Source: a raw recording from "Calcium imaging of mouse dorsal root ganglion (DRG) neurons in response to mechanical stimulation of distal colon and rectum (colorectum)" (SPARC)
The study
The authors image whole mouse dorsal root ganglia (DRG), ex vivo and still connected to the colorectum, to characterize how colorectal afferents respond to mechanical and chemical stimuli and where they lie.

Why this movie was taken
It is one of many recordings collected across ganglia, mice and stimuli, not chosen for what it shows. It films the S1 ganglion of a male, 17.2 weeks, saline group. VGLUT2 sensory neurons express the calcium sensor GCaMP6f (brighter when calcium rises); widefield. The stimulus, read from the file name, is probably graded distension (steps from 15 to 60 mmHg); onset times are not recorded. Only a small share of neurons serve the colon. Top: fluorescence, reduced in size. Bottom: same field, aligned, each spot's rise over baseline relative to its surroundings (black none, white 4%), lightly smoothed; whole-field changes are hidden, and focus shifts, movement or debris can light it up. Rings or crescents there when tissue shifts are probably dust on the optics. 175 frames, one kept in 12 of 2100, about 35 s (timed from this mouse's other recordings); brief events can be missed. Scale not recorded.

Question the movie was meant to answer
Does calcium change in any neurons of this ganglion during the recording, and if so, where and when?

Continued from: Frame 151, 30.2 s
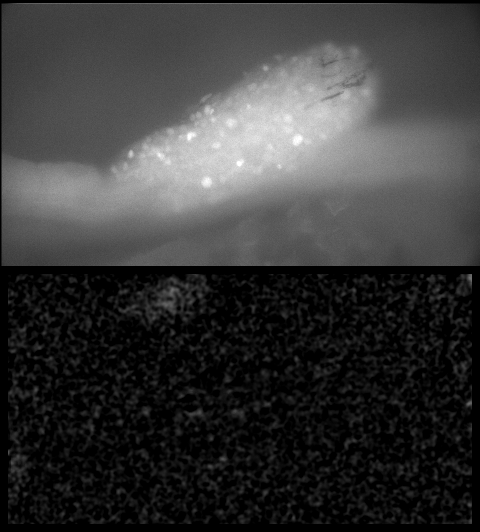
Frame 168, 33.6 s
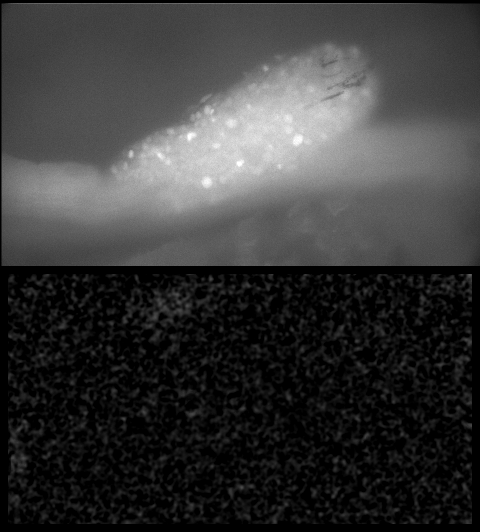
The lower-edge neurons stay weakly active, one after the other. The cell farther from the large bright neuron carries its small rise to a peak near 30.4 s, holds about 2% until roughly 31.2 s, and is silent by 32.2 s after one last faint flicker. Scattered single spikes would keep calcium slightly raised like this while pumps and buffers work. Its neighbour, at baseline since about 29.6 s, then gives a brief transient of its own, rising by about 4% at 32.8 s and fading to near noise by 33.6 s. The tissue holds its position throughout, so movement does not explain either event, and their separate timing again marks two cells.

The mid-ganglion neuron has had no clear transient since about 22.7 s; the weak paired marks there drift in and out without a rise and decay.

A pinpoint beside the dark strands at the blunt end lasts only a few tenths of a second around 31.8 s. A soma clearing calcium should usually fade more slowly, so local movement is likelier than firing. The haze outside the ganglion persists and weakens by 33.6 s, carrying no sign of neuronal activity. If distension was under way, it recruited no further visible neuron here.

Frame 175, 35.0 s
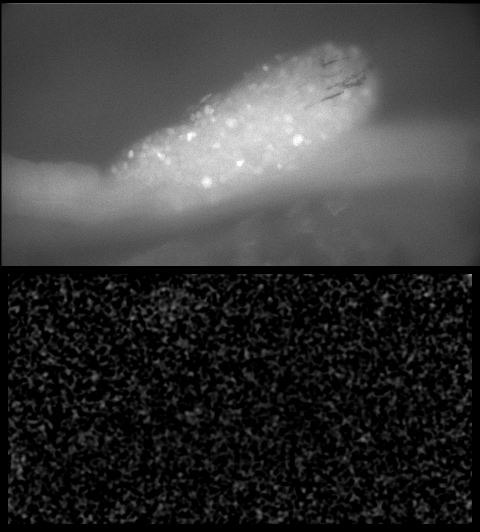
The ganglion ends the recording quiet, with the active neurons apparently at rest and their calcium held near baseline by pumps and buffers. None of the lower-edge or mid-ganglion sites gains a compact spot that rises and decays after 33.6 s. The weak mid-ganglion marks around 34.0 to 34.2 s do not outlast the flicker. The coarser grain at 35.0 s also covers areas without somata, so it reflects noise, though it could hide a small calcium rise.

The lower-edge neuron nearer the large bright cell has been silent for only about two seconds and its neighbour for about three, ordinary pauses for both. The mid-ganglion cell has been silent for about 11 s, much like its silence before 11.7 s. Reduced gut input could explain this, but so could irregular spontaneous firing.

Across the recording, calcium probably changed repeatedly in three neurons, two neighbours at the lower edge and one in mid-ganglion. A fourth site across the moderately bright soma probably changed too, up to about 18 s, though a crescent often overlaps it. Their staggered transients show no shared, stepwise recruitment by distension, and nothing here identifies them as colonic.

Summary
Each neuron in this S1 ganglion sends one branch to peripheral targets, some in the colorectum, and one to the spinal cord. Spikes invading the soma open calcium channels and GCaMP6f brightens; pumps and buffers then clear the calcium. Most visible somata stayed near baseline for all 35 s.

Two neighbouring dim or deep neurons near the lower edge, about one soma width apart, probably fired repeatedly. The one nearer the large bright cell was active at 1.2–2.0, 7.4–8.2, 9.7–10.5 and 11.3–11.9 s, longest from 13.1 to 15.5 s, then at 17, 22.7, 24.1, 29.2 and 32.8 s. The farther one was active at 0.2–1.4, 2.6–3.8, 7.2, 8.0, 13.5 and 14.7 s, longest from 18.7 to 20.5 s, then at 25.5, 29.2 and weakly 30.2–31.2 s. A mid-ganglion neuron flashed at 11.7 s, fired two large volleys between 12.5 and 16.1 s (rises of 11–12%), cleared by about 17.5 s, and fired again at 20.9 and 22.7 s. A fourth site, overlapped by a crescent, brightened and dimmed repeatedly until about 18 s. Most transients faded within 0.4–1 s. In this kind of preparation one spike usually gives a rise above 3% (PMC6513768), so the smaller transients may be single spikes.

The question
The movie answers this partly. Calcium changed, with good support, in three neurons: the nearer lower-edge cell (best seen at 11.3–11.9, 13.1–15.5 and 24.1 s), the farther one (1.2, 3.4, 18.7–20.5 and 25.5 s) and the mid-ganglion cell (12.5–17.5, 20.9 and 22.7–23.5 s). Their spots are soma-sized, stay in place and decay while the tissue is still, and all three light up in three other recordings of this ganglion. The fourth site is probable: it varied while its crescent was steady, and it fired strongly in another recording thought to be distension. None stands out as a distinct bright soma at rest, and small or brief events could be missed. With no onset times, the movie cannot show whether distension drove the firing, and it shows no stepwise recruitment or evidence that these cells serve the colon.

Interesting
1. The two lower-edge neighbours rose together at about 1.2, 7.3, 8.0 and 29.2 s, yet each had its longest episode largely without the other, so they are separate cells and not a soma and its axon. Over this recording their joint rises are no more frequent than chance would give. Sure of two sources, unsure of any link. Coupling between neurons through satellite glia is reported in mouse ganglia (PMC9916822); full-rate recording with and without gap-junction block would test it.

2. These neighbours and the mid-ganglion cell also fire, at irregular times, in two recordings made with fluid flow along the lining. In earlier work no S1 afferent answered both distension and flow (PMC6513768), so some of this firing is probably ongoing activity. Moderately sure. Recording with no stimulus and pressure logged, then silencing the peripheral nerve, would show where it starts.

3. The mid-ganglion cell's long episode looks like a plateau only because it exceeds the display ceiling: it fell from about 12% to 4–5% by 14.5 s and rose again, and its falls after 16.1 and 22.7 s lost half their height in a similar 0.6–0.7 s. It probably fired repeated volleys with ordinary clearance. Fairly sure. Simultaneous electrical recording would count the spikes. Whether the volleys follow pressure steps needs the onset times.

